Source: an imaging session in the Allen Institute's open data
# A motor cortex that discharges every two seconds and stops when the mouse drinks

This mouse was meant to learn to move a water spout with its motor cortex. It showed no sign of learning in this session, and its cortex was busy with something else. About 24 times a minute, the whole imaged patch brightened within a tenth of a second and then faded. The events were large, stereotyped and rhythmic, and they resemble the interictal spikes that epileptic tissue produces between seizures. I call them discharges, without implying a diagnosis, because no electrical recording was made.

Behaviour could switch them off. In the first second after each of 54 rewards, not one discharge occurred. The session therefore shows a cortex moving between two modes, an idling rhythm and a state that goes with drinking. It also shows how an animal can collect rewards from a brain-computer interface with no evidence that it controls it.

## The circuit and the task

The cells are excitatory neurons 125 micrometres deep in primary motor cortex, at the top of layer 2/3. Neurons in this layer excite one another, combine sensory and thalamic input, and drive the deeper neurons that send commands out of the cortex. The mouse, a female nearly a year old, made the calcium indicator GCaMP6s throughout its excitatory cortical population (Slc17a7-Cre;Camk2a-tTA;Ai94). The experimenter picked 66 cells, which were imaged about 19 times a second. Each cell's signal also contains light from the neuropil, the mesh of axons and dendrites around it.

Each trial began with the spout drawing back and a tone. The head-fixed mouse then had ten seconds to bring the spout within reach, which took nine steps of about 0.7 millimetres. A lick released the water. The spout stepped when a control signal computed from the cells crossed a threshold, and stepped faster as the signal rose. After a few short runs with no behavioural record, there were 28 trials at a slow spout setting and a main block of 113 at a faster one, 26 minutes together. Counts of discharges and their timing relative to reward cover both blocks. Other numbers come from the main block unless stated.

In the usual form of this task one neuron controls the spout, and mice improve within about 40 trials (Daie and colleagues, 2026, preprint). Here all 66 took part. Thirty-three pushed the control signal up and 33 pulled it down, each in proportion to its brightness. I inferred this rule from the spout's movements, which followed the signal by about 65 milliseconds. Replaying the recorded activity through the rule reproduces the outcome of 95% of trials.

## The tissue discharges in a steady rhythm

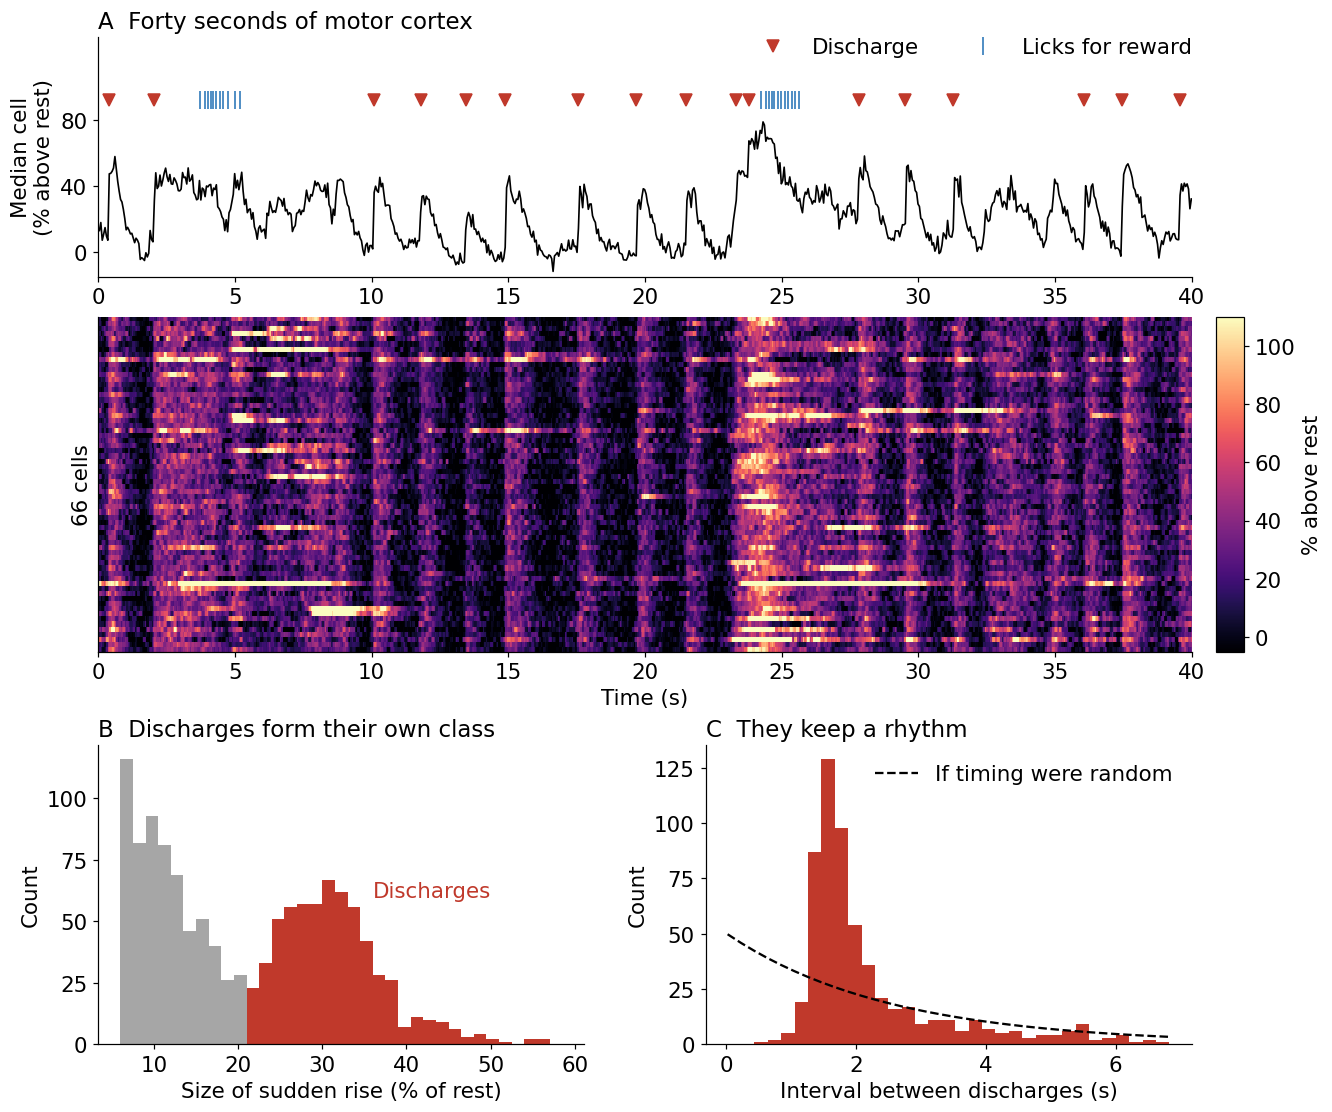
The cortex produced 615 discharges. A typical one raised fluorescence by 31% of its resting level, and the middle half lay between 27% and 34%. These jumps formed their own peak, apart from the many smaller fluctuations. Each was complete in about 0.1 seconds and had faded by half at 0.6 seconds.

The median interval was 1.8 seconds, and 65% of intervals fell between 1.2 and 2.2 seconds. Only 1% were shorter than a second, where random timing would give 33%. The rhythm did not depend on the 66-cell task. A calibration recording made beforehand had the same rate, 24 a minute, and nearly the same size, 30%.

Brain movement, though tracked only sideways and about once a second, is a poor explanation. The tissue was displaced by 0.8 micrometres on average, both just after discharges and between them. Movement should also dim some cells while brightening others, yet all 66 brightened. No sudden field-wide dimming reached the size of a typical discharge.

Similar events are known in mice that express GCaMP6 broadly. Steinmetz and colleagues (2017) recorded them electrically and optically, at about 0.1 to 0.5 per second, with a refractory period of 0.5 to 1 second. They were largest over somatosensory, motor and frontal cortex, and were prevented by holding back indicator expression until seven weeks of age. That survey's table of imaged lines does not include this exact gene combination, and two close relatives had a low incidence. The match in rate, shape and location makes epileptiform activity the most likely reading here. An unusually abrupt form of the normal slow rhythm of drowsy cortex remains possible.

The rhythm probably arises because each wave of excitation leaves the network unable to fire another for a second or so. Longer waits did not build larger jumps. Discharges that ended a wait of more than three seconds rose by 29%, against 33% in a regular run, but they started from a brighter background and peaked no lower.

## A shared glow rises first, and a few cells answer late

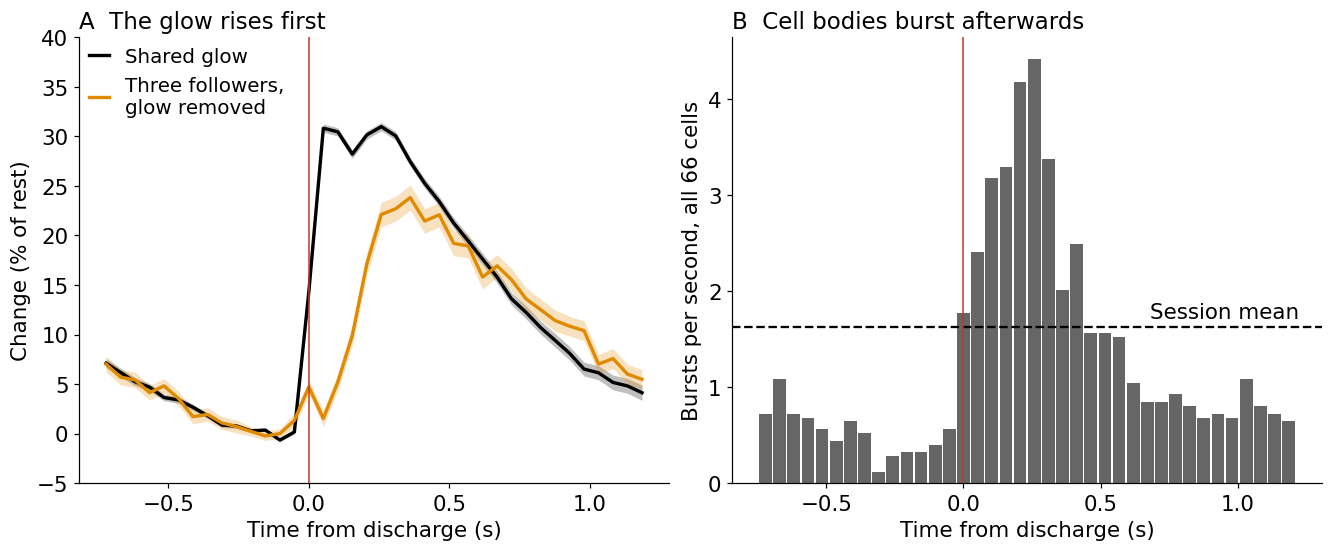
At first sight every neuron fires in every discharge. But the jump was nearly the same in all of them, from 25% to 41% on average. It was 31% in the third of cells with the least activity of their own and 32% in the third with the most. A signal so indifferent to the cell is most likely a glow from the surrounding neuropil. Without this shared glow, the typical correlation between cells' smoothed signals fell from 0.53 to about zero, although the most active cells kept about 0.1.

Beneath the glow, cell bodies were sparsely active. Their bursts, meaning abrupt calcium rises in a single cell, typically added about 100% of resting fluorescence. The median cell had one every two minutes, and ten cells produced 53% of the 2,002 bursts. Only 1.5 of the 66 cells burst with an average discharge, against 0.9 in an arbitrary half second. A third of discharges recruited none. These are lower bounds, since population imaging misses most single spikes (Huang and colleagues, 2021).

The timing was orderly. In the half second before a discharge, as in other dim moments, the population fell to 0.4 bursts per second, a quarter of its mean of 1.6. Bursting then climbed to 4.4 per second, peaking a quarter of a second after the glow jumped. The glow itself dipped and made a second crest at that moment.

Three cells, which I call followers, burst almost only in this wake. Of their bursts, 87% came within half a second of a discharge, a period that covered 20% of the time. The figure was 88% in the first block, which played no part in choosing them. Their typical delays were 0.15, 0.21 and 0.26 seconds. Even the most faithful of them burst on only one discharge in five.

So discharges arose from local quiet, and the sampled cell bodies did not lead them. My guess is that a volley arrives through axons and dendrites from deeper layers or another area. Fast inhibition would hold most cell bodies down, and a few would fire as it wore off. A slower rise of the indicator in cell bodies could account for part of the delay.

## Drinking shuts the rhythm off

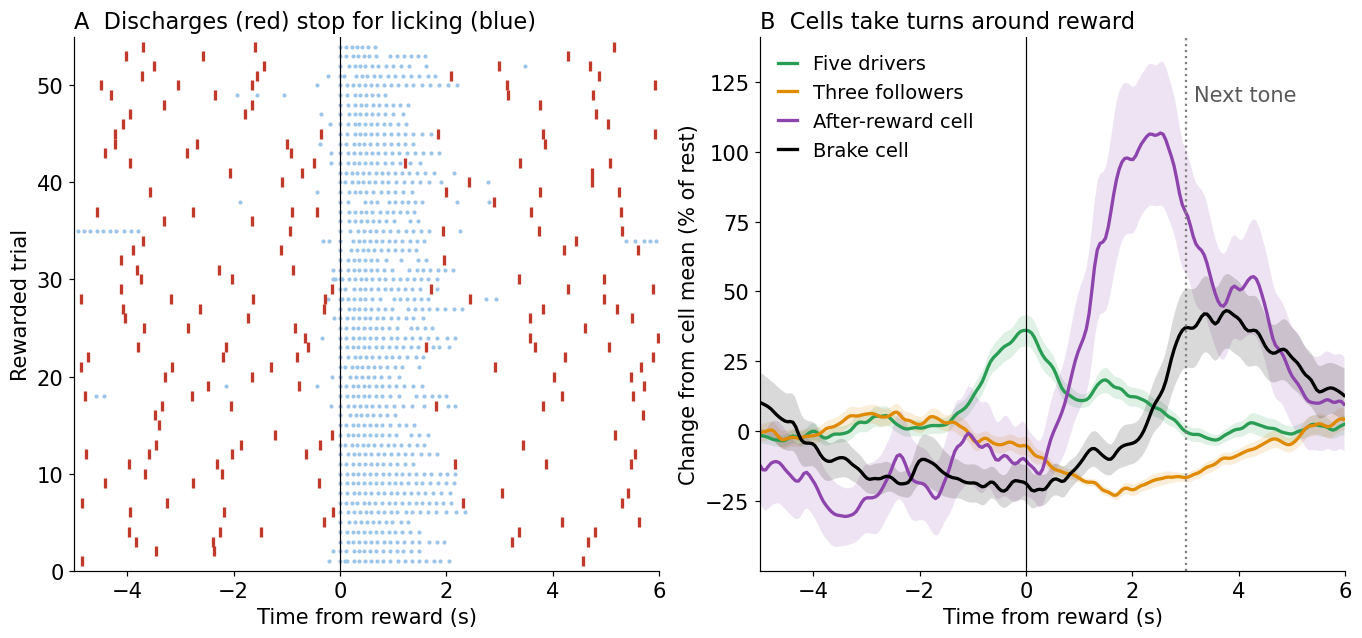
When the spout arrived, the mouse licked about eight times a second, typically for a second and a half or more. The first 1.5 seconds after the 54 rewards held one discharge, where chance predicts 32. The earliest came at 1.2 seconds, and the median wait was 3.8 seconds. The followers fell silent too, with no bursts in that window against 13 expected.

Rewards tended to follow surges of activity, so the network might simply have been spent. But unrewarded moments with the same recent brightness, and the same time since the last discharge, predict about 25 discharges for the main block alone. Nor was the end of a trial enough: missed trials were followed by 56 discharges against 51 expected. The cells were not generally silenced either, since together they kept bursting about twice a second during licking. Smaller shared jumps of 12% to 21%, which did not recruit the followers, carried on undiminished, with 19 against 14 expected.

Water may not be necessary. Just after spout contacts that earned nothing there were 4 discharges against 11 expected. The three longest pauses, of 17 to 25 seconds, all included scattered contacts. Two came with brain shifts of 4 to 5 micrometres, as if the mouse were grooming or adjusting its posture. The start of a trial seemed only to postpone discharges. There were 16 in the half second after the tone and 39 in the next, against 28 expected in each.

The likely mechanism is a change of cortical state. Cholinergic and noradrenergic axons across the cortex become more active with movement and arousal (Collins and colleagues, 2023), and these transmitters are known to break up slow synchrony. Steady input during licking could also deny the network the quiet from which discharges arise. This session cannot separate licking, reward and arousal.

## A reward lingers into the next trial

Different cells took turns around a reward. The cells that pushed the spout home peaked as it arrived. Another cell rose during drinking on about half of the rewards. Its average peaked after two to two and a half seconds, about 100% of resting fluorescence above its usual level. It showed almost no average rise after a miss. Other cells rose later still, around the time of the next tone.

The population therefore began a trial in a state that depended on the last one. On held-out trials, activity in the second before the tone identified the previous outcome with a score of 0.79, where 0.5 is chance and 1 is perfect. The score was 0.75 over the first 1.5 seconds of the new trial and 0.52 over the next 1.5.

This trace had no detectable consequence. The mouse succeeded on 46% of trials after a reward and 38% after a miss, a difference well within chance. Activity at the start of a trial did not predict its outcome. The trace is probably the tail of drinking and the movements that follow it, prolonged by the slow indicator, and need not be a memory.

The tone itself barely registered in the cell bodies. At most four changed reliably, by about 10% of resting fluorescence or less. All 66 together distinguished the second after the tone from the second before with a score of just 0.62.

## The discharges cancel, and six cells weigh most on the spout

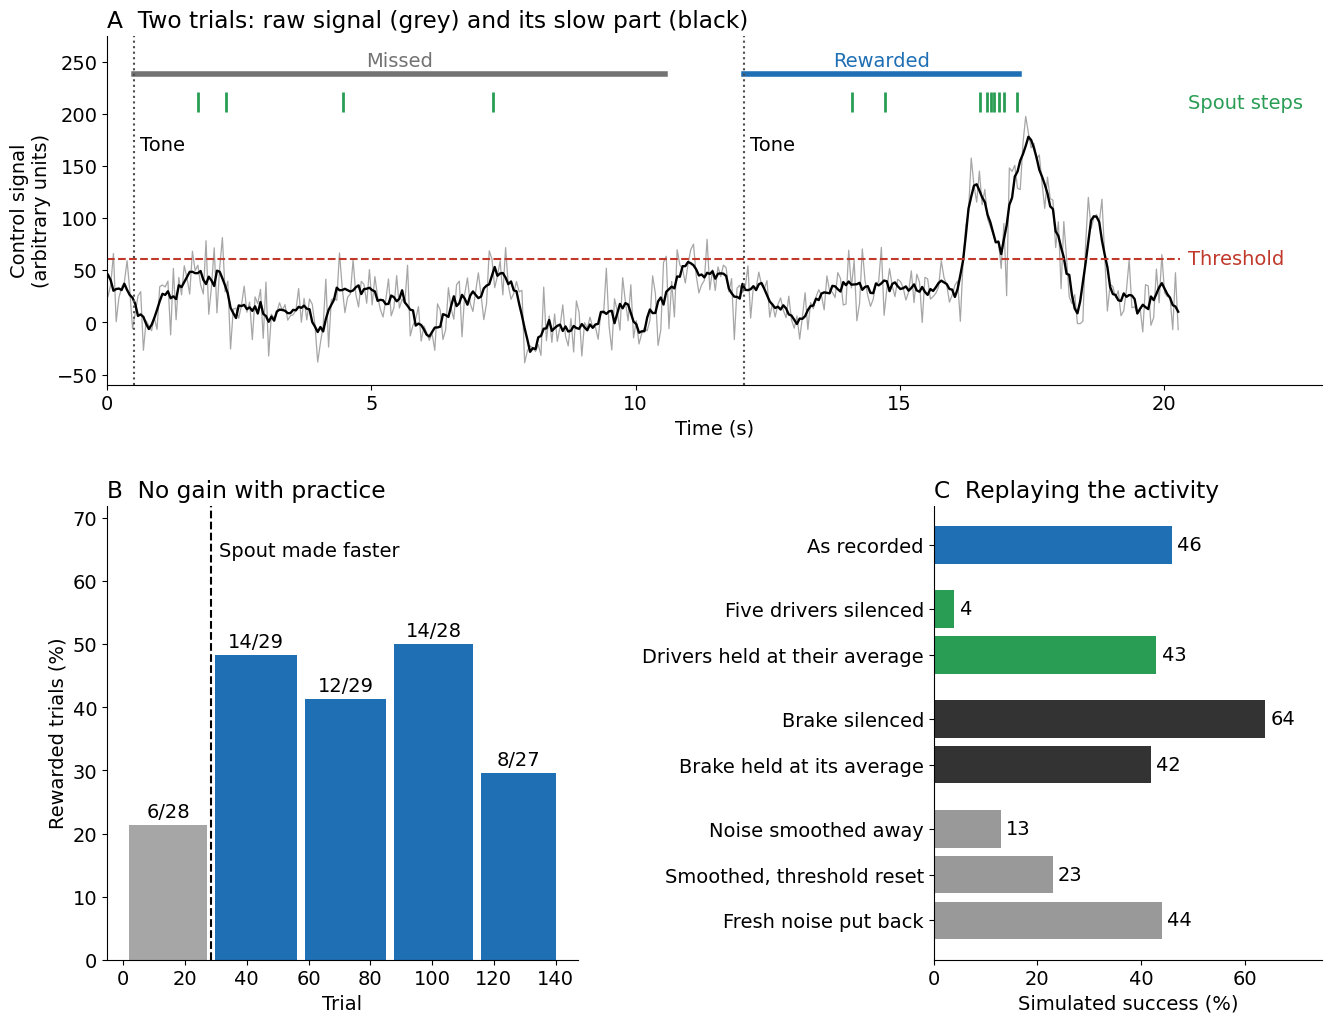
Because half the cells pushed and half pulled, the control signal was nearly blind to the largest event in the tissue. Opposing weights cancelled 97% of a discharge's jump. The shared glow explained 87% of the variance in a plain average of the cells, but only 5% in the control signal. Some rhythm still leaked through. The spout took 0.4 steps per second in the quiet before a discharge and 0.9 just after.

The slow changes that remained were dominated by a few bright, active cells. Successful trials usually ended in a rush, with four of the nine steps in the last second. Five pushing cells, the drivers, supplied 67% of the rise in that second, or 59% when drivers were chosen on some trials and judged on others. Two of them were so alike, with a correlation of 0.82, that they may be close partners or parts of one neuron. One pulling cell acted as a brake and alone accounted for 28% of the signal's slow variance.

The recorded activity would have brought the spout home in 46% of arbitrary ten-second stretches. With the drivers' own activity removed, that fell to 4%, against 34% for five other pushing cells. Without the brake it rose to 64%. These are calculations on the recording, and no cell was actually silenced. The leverage came mostly from shifting the signal's average level. Holding the drivers steady at their average still gave 43%, and doing the same to the brake gave 42%.

The final rush was not private to these cells. Total bursting rose to 4.0 per second, and at least two pulling cells rose alongside the pushing ones. With the glow removed, the best single cell identified the last second before arrival with a held-out score of 0.69. Eight cells reached 0.77 and all 66 reached 0.82, partly because these same cells moved the spout. But the glow alone gave 0.76.

Rewards probably came when a broad surge, perhaps accompanying a body movement, happened to favour the pushing side. Some of the surge may also be a response to the approaching spout. The glow was brighter when the spout was near, even at the same control signal, and before 19 of the 54 rewards the mouse was already touching it.

## Measurement noise took most of the steps

Summing 66 cells also sums their measurement noise. The fast flicker in each cell was independent of that in the others, and its variance grew in proportion to brightness, as photon noise does. Flicker of this kind made up about 40% of the variance of the control signal.

The spout never stepped backwards within a trial, so it collected upward flickers like a ratchet. For 64% of the 773 steps, the signal averaged over a quarter of a second was below threshold. Even missed trials gathered a median of five of the nine steps needed. Smoothing the flicker away cut replayed success from 46% to 13%, or to 23% with the threshold reset for the smoother signal. Adding artificial noise of the same size restored it to 44%.

Neural activity still set the odds, by carrying the signal near the threshold or away from it. But from the animal's side, many spout movements probably followed no distinct act of its own.

## Success doubled, but the cortex did not improve

The mouse earned reward on 21% of trials in the first block and 42% in the second. That looks like learning, but between the blocks the spout was made 2.4 times more responsive, and the water valve was opened for longer. Replayed at the faster setting, the first block's activity succeeds in 52% of stretches, slightly more than the second block's 46%.

Across quarters of the main block, success ran at 48%, 41%, 50% and 30%. The threshold was evidently set so that the control signal exceeded it for 30% of the calibration recording. It did so for only 15% of the first block and 12% of the main block. The five drivers together burst 22, 18 and 18 times a minute in those periods. The cells also did not time their activity to the trials. Replay succeeded 40% of the time from the real tones and 46% from tones shifted to arbitrary times.

Only 3 of the last 22 trials were rewarded. Discharges rose then from 22 to 29 a minute, partly because fewer rewards interrupted them. The rest of the rise would fit a sated or drowsy animal. But the resting level of the control signal also slid downward as the image drifted, so the late slump may be partly optical.

## What this cortex suggests

In this one mouse, superficial motor cortex had a default rhythm of large discharges. They seemed to lie mainly in the neuropil, drew a few cell bodies after them, and gave way almost completely during drinking. The fluorescence that looked like near-total synchrony concealed sparse and varied firing.

It is tempting to blame the discharges for the failure to learn, but one session can neither show nor exclude that. Trials that succeeded and trials that failed had about the same number of discharges in their first four seconds, 1.7 and 1.8. Mice with such events can behave largely normally (Steinmetz and colleagues, 2017). The task gives reasons enough: 26 minutes is short, the feedback was noisy, and the rule set cells that tended to surge together against one another. Even so, broad surges paid. The spout stepped about five times faster in the brightest fifth of moments than in the dimmest. My guess is that becoming more active as a whole was this cortex's easiest route to water, and that it had not yet learned to take it on cue.

